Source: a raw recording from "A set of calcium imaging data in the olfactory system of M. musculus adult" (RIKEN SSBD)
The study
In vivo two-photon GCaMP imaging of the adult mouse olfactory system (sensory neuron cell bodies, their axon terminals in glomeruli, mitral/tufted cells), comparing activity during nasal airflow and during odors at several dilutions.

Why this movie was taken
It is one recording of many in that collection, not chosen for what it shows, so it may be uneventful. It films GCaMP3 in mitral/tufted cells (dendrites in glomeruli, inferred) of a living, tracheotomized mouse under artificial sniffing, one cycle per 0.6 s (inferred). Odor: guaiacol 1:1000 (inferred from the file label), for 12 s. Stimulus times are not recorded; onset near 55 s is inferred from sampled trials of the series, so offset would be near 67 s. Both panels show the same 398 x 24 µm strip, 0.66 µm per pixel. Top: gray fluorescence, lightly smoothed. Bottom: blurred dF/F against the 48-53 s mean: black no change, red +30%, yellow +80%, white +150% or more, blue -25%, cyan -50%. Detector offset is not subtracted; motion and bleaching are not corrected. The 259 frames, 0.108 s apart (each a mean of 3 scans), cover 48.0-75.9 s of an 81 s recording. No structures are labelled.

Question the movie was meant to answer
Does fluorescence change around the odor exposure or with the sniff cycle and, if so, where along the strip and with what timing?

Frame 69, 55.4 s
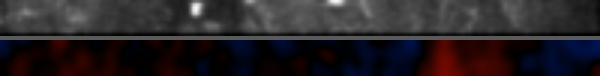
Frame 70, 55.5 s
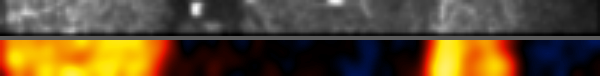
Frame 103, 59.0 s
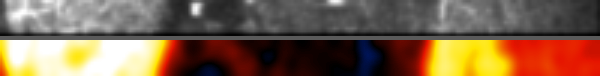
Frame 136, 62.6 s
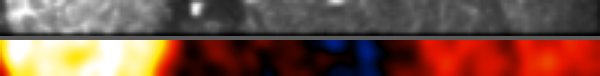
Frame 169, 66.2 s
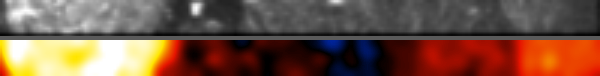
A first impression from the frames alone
One glomerulus leads the odor response, fades while odor should still be on, then re-ignites sniff by sniff after the expected offset and does not decline. Seen: this territory starts first at 55.4 s, peaks near 180%, falls to about 20% by 66 s and about 12% near 68.0-68.6 s. It then returns in sniff-locked steps from 68.7 s to 75-120% and holds there to the end. The left dendrites answer every sniff until 67.1 s, so odor had not left the nose during the fade. The return begins only once the left response has collapsed. My notes record the same pattern in three repeat trials. Known: the most sensitive sensory neurons can fall silent at saturating odor (PMC8369031), and odor can clear incompletely under artificial inhalation (PMC6597857). Inference: the territory may respond best to a middle concentration, passed quickly at onset and slowly during clearance, so a high-affinity input reports low residual odor after strong odor. Release from presynaptic or lateral inhibition remains possible, but alone it does not supply a sniff-locked drive. A second compound or a contaminated odor line could also produce the late phase.

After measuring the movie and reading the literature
A smell-sensing spot fades, then returns afterwards
In four repeat recordings of one spot in a mouse's smell centre, a small area answered a strong smell, faded almost to nothing while a neighbouring area kept answering every sniff, and then answered each sniff again after the smell should have ended; the cause was not tested.

What could not be tested comes first. No weaker dilution, odor detector trace, axon-terminal recording or drug was available, so the cause is inference. All four movies are repeats of one field with one odor.

A strip of mouse olfactory bulb, with indicator inferred to be in mitral/tufted dendrites, was filmed while guaiacol 1:1000 was given for about 12 s under artificial sniffing. In 4 of 4 trials the territory at 283-340 µm rises (1.84 dF/F in the main movie), decays to about 0.2 while a neighbour is still driven, and returns to 0.52-0.56 of its peak after the neighbour has collapsed.

The neighbour is a useful control. Its swing per sniff stays steady throughout the odor, so delivery and sniffing did not fail during the fade. After two low sniffs the right territory returns in steps at the 0.60 s sniff period. Its sniff locking goes from 0.016 to 0.231, in the same spatial pattern as at onset. Motion, saturation and repeated frames do not explain this, nor can averaging or a fixed baseline. The excerpt stops before the return ends.

Two details change. The right territory does not measurably lead. And the fade takes about 2.7 s, so a loss of response that builds up fits better than a preference for a middle concentration crossed quickly.

Is odor still present afterwards? In 4 of 4 trials the left territory still follows each sniff, about 7-10 times more strongly than before odor and 0.05-0.09 s later in the cycle, and not by scatter from the right. The return has the phase of the odor response, not of the weak pre-odor response. Both fit residual odor better than a change of airflow.

Some measurements go against it. The return shows little or no added delay and no clear decline, and the left residual swing does not shrink, so washout is not seen. A small late rise of sniff locking in the middle strip could reflect airflow.

I favour overdriven, sensitive sensory neurons that recover when odor falls (0.45). Bulb inhibition released at offset (0.30) cannot be separated from it here, and a second compound (0.12) remains possible.

The parts are known. The nearest paper opened, PMC8059884, shows glomerular input adapting more at higher concentration. PMC13066794 describes activity after offset, and PMC8369031 silent sensory neurons. What is left as new is the large sniff-locked return of the same territory within one trial, not found in the passages read. The probable source and Lecoq 2009 could not be opened, and the source may plot this trace.

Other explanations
1. Bulb inhibition (presynaptic or interglomerular) recruited by odor and released at offset, with residual odor as the drive (about 0.30). For: responses that rise then fall with concentration are common in mitral/tufted glomeruli and modelled as inhibitory (PMC11908152); post-odor activity is described (PMC13066794). Against: that paper says its drop is not rapid adaptation, whereas here the response starts maximal and fades over seconds. These movies cannot separate this from the best explanation.

2. Second compound, contaminated line or valve event (about 0.12). For: no delivery record; same timing in 4 of 4; no decline of the return. Against: same territory as the onset response, and the left shows no second rise. A contaminant selective for this glomerulus remains possible.

3. OFF response or afterimage without residual odor (about 0.08). For: persistent post-odor glomerular activity is reported. Against: the return is sniff-locked, and the left keeps an excess sniff response.

4. Changed airflow or pressure after the valve (about 0.04). For: pressure-linked post-odor responses in lateral-bulb input (PMC6768483); sniff locking at 170-275 µm is 1.2 to 3.5 times its pre-odor value late, small in absolute terms. Against: the far-right territory, the most sniff-locked before odor (0.044-0.059), falls to 0.017-0.032 late, and the return has the odor phase, not the pre-odor phase.

5. Imaging or processing artefact (about 0.01): checks in checks. Averaging 3 scans and blurring cannot create a fade in one territory with the opposite course in another; the dF/F baseline is one fixed window. The excerpt hides the end of the return. Indicator saturation may flatten the right's early sniff swings.

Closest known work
Nearest opened: PMC8059884. Same: glomerulus-specific change from sustained to strongly adapting responses at higher concentration, in glutamate onto mitral/tufted dendrites under 2 Hz inhalation. Differs: 4 s odor, and no return after offset in the passages read. Left as new relative to it: the large sniff-locked return of the same territory within one trial.
- PMC13066794 (opened): mouse mitral/tufted glomerular activity after offset, anticorrelated with the odor response. Differs: population vectors, 5 s odor, no sniff-locked return of an initially strongest responder in the passages read.
- PMC8369031 (opened): review; sensitive sensory neurons should respond at onset and then fall silent. Mostly in vitro; says glomerular imaging rarely shows it.
- PMC11908152 (opened): responses that rise then fall across concentrations, attributed to inhibition, not within-trial adaptation.
- PMC6597857 (opened): small transients right after odor, ascribed to incomplete clearance.
- PMC6768483 (opened): post-odor responses in lateral-bulb input at 0.1% but not 1%, with pressure effects.
- PMC3578271 (opened): offset responses in juxtaglomerular cells.
- Not openable: Lecoq et al. 2009, 'Peripheral adaptation codes for high odor concentration in glomeruli' (PMC6666444), probably closest for the fade; Reisert and Matthews 1999 (PMC2269541).

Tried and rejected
- 'Leads the response': not resolved; same threshold frame in 4 of 4 trials.
- Instantaneous bell-shaped concentration tuning as the whole story: weakened, the left swing is flat while the right fades over seconds.
- Left residual as scatter from the right: rejected, the strip between lacks it and the phases differ by about 0.15 s.
- Return as an enlarged pre-odor airflow response: disfavoured by phase and by the far territory's falling sniff locking. The middle strip's small late increase goes the other way.
- Drift, duplicated frames, saturation: not supported.
- Carry-over between trials: raw right baseline 0.168-0.172 in the four trials, so no visible build-up.
- Looked for washout of residual odor: the left mean declines, but neither its residual sniff swing nor the right plateau does. This goes against the favoured reading.
- The source paper was not found.

